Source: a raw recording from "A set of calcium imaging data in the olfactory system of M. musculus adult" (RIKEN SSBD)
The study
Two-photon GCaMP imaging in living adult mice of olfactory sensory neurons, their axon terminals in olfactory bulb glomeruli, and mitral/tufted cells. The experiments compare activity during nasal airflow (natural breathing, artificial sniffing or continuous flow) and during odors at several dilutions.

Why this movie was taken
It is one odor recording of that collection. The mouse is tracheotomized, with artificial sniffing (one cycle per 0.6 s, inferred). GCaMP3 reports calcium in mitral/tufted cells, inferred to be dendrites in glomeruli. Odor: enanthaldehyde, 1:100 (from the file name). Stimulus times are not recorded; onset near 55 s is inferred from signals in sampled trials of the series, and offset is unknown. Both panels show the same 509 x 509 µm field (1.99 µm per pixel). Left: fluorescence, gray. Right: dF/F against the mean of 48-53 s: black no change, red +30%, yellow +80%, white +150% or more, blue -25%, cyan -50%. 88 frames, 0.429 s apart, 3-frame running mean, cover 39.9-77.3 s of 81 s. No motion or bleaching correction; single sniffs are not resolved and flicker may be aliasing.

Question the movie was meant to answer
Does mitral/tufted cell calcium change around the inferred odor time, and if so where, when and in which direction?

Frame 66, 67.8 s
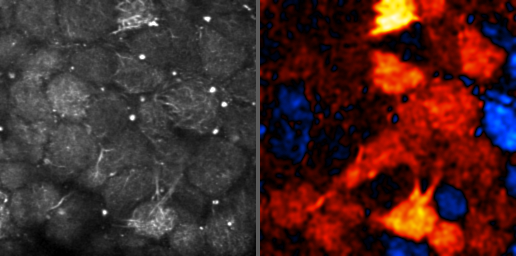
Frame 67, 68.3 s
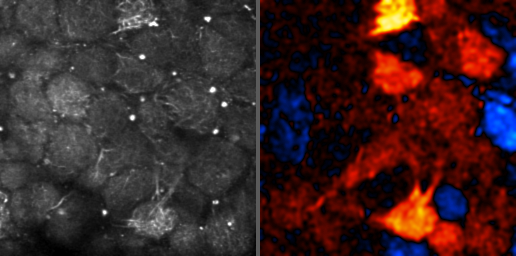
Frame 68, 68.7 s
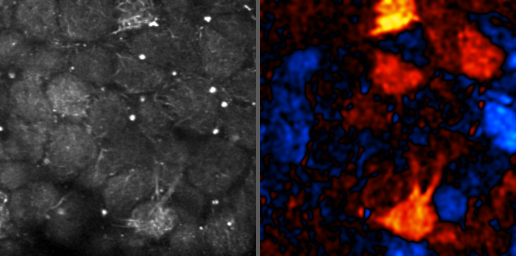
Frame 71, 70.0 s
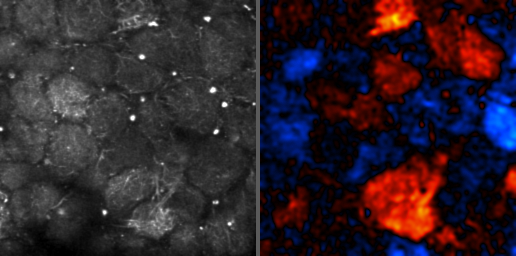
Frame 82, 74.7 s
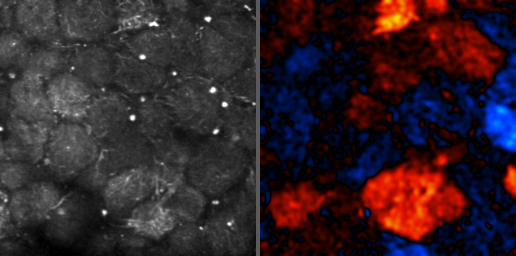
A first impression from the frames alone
An ordered late wave starts as the odor response collapses and reverses the sign of two suppressed glomeruli. Seen: as most tufts collapse, the right-edge patch turns from suppressed to raised. The broad glomerulus, active at onset but back at reference by 67.8 s, then rises a second time. The small glomerulus, about -15% during odor, crosses reference near 70 s and reaches about +20%. All three stay raised to the end, and the notes record that two repeats show the same wave and that sniff rhythm returns or strengthens in these glomeruli. Inference: candidates are renewed airflow-driven input once odor no longer masks it, lifted GABAergic inhibition, sensory axons leaving depolarization block, or a slower ligand such as an acid or alcohol made from the aldehyde by nasal enzymes. The start during the collapse fits the first three better than a metabolite. The different delays are not explained by one shared release from inhibition.

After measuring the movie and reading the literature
A few glomeruli wake up after odor ends
In three repeats in one mouse, as the response to a strong odor collapses, three spots in the smell center brighten one after another, and one of them had been clearly below its resting level during the odor in every repeat.

What cannot be tested comes first. There is one odor duration, no valve trace, no blank-air trial and no axon imaging, so neither locking to odor offset nor any cause is shown.

What is seen is robust. Most glomeruli are active for about 12 s and collapse near 67.5 s. Then three regions rise in 3 of 3 trials: a patch on the right edge, a broad glomerulus that had just fallen to reference, and a small one held 14-27% below reference during the odor that ends 19-37% above it. Half-rise times average about 68.6, 69.2 and 70.2 s, in the same order in 3 of 3 trials and in both display panels; 11 of 12 trial-by-threshold tests agree. The change is 11-31 times pre-odor variation. Drift is under half a pixel, and three-frame averaging cannot create rises lasting seconds, though it leaves the smallest gap unresolved.

The first reader overstates one point. Sign reversal is repeatable in one glomerulus (3 of 3); the edge patch reverses in 2 of 3 by the pixel test. A larger suppressed glomerulus never reverses (3 of 3). A lower-left glomerulus also re-rises without keeping a fixed place in the order.

The sniff rhythm adds mechanism hints. In the edge patch it grows 3-6 times over pre-odor levels (3 of 3). In the small glomerulus it disappears during odor and returns, but only to its earlier strength, although mean calcium overshoots. So the reader's 'returns or strengthens' holds as 'returns' there. The overshoot seems tonic and is not explained by more sniff drive. The small glomerulus keeps its earlier phase relative to two other sniff-locked glomeruli, while the edge and broad regions change relative phase. One shared release therefore does not explain all three, as the reader suspected.

I favor (about 50%) sniff-driven input resuming after odor-induced suppression, with falling residual odor (about 23%) likely for the edge and broad regions and internal rebound possible for the small one. Evidence against includes the suppressed glomerulus whose rhythm never recovers, and the weak match between the late rise and the pre-odor sniff map. A slow metabolite is less likely: reported delays are 50-200 ms.

The kind of event is known. Mitral/tufted glomeruli suppressed by an odor can rebound afterwards for seconds, and nearby juxtaglomerular OFF cells track odor offset. The source paper could not be read. What remains as possibly new is modest: the repeatable order of three glomeruli and their differing sniff-band behavior, in one mouse.

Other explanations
1. Falling residual odor re-enters the sensitive range (exit from depolarization block, or from dose-dependent inhibition): about 23%, and the leading idea for A and B. For: both are excited briefly or most strongly at onset and again after offset, with late sniff rhythm at a shifted relative phase. Against: C has little or no onset response. No lower-dilution trial tests it.

2. Cell-intrinsic or circuit rebound, or cortical feedback, without extra sensory drive: about 13%, mainly for C. For: C overshoots with no rhythm gain. Against: A's rhythm grows 3-6x.

3. Slow metabolite such as heptanoic acid: about 10%. For: aldehydes reach acid-sensitive glomeruli through nasal metabolism, with altered sniff timing. Against: reported delays are 50-200 ms, not about 13-15 s. A product masked by the parent odor is not excluded.

4. Artefact: under 4%. See tests in tried_and_rejected.

A fixed delay from odor onset is a separate timing question that these movies cannot exclude under any of these causes.

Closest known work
Nearest: PMC13066794 (opened; iScience 2026), two-photon mitral/tufted glomerular imaging in awake mice. Post-odor activity is anticorrelated with odor activity, suppressed glomeruli show rebound excitation, and it lasts seconds; release of odor-evoked inhibition is proposed. Same compartment and same sign reversal as C. Different: awake, 5 s odors, other odors; the passages read show no fixed rise order or sniff-band analysis. Left as possibly new: the repeatable order of three glomeruli and the sniff-band behavior, one mouse.

PMC3578271 (opened, passages): juxtaglomerular OFF cells that track offset when duration varies. Other cell class; has the test missing here.

PMC8059884 (opened, passages): mitral/tufted suppression nearly always accompanies reduced glutamate input. Supports an input-level origin for suppression; no post-offset reversal in passages read.

PMC13684750 (opened, partly): aldehydes activate acid-sensitive glomeruli after nasal metabolism, 50-200 ms lag. Relevant to the metabolite rival; timescale differs.

PMC3610170 (opened, passages): apparent offset responses can come from sniff bursts in awake mice. Unlikely here if the inferred artificial sniffing is right.

PMC6397952 (opened, passages): some mitral/tufted cells prefer concentration decrements.

PMC4672005, PMC7335155, PMC11908152, PMC6597857 (opened, passages): no equivalent seen.

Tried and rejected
Drift: at most 0.4 px in a trial. Saturation: 0.1% of gray pixels.

Display scaling: gray and color panels give the same order, though both derive from one recording.

Three-frame running mean: it blurs times by about one frame and damps the sniff band, so gaps of 0.2 s (A to B in file 1) are unresolved. It cannot create a rise lasting many seconds or a rhythm confined to some glomeruli (dark control flat).

Baseline choice (48-53 s): A was already +11 / +3 / +24% at 39.9-42 s, so A's late level partly overlaps earlier fluctuation in file 3, yet ends 3x higher. Bleaching would lower, not raise, late values.

Scan-line delay is fixed per position, so it cannot cause phase changes over time; at aliased sampling the direction of a shift is not interpretable.

Bleed from B into C: rejected; C rises later, climbs or holds as B decays, and its ring to the right and below falls.

Unequal windows: they had made C's rhythm look stronger after odor; matched windows show only a return to baseline, so that claim is dropped.

Bottom-edge patch in my earlier draft: a misread of coordinates; (251,180) is region A.

Trial jitter: onset and collapse shift together by about 0.5 s, so it cannot separate onset from offset locking.

Late map against 40-42 s map: Spearman -0.16, -0.06.

No search remained for a last query.

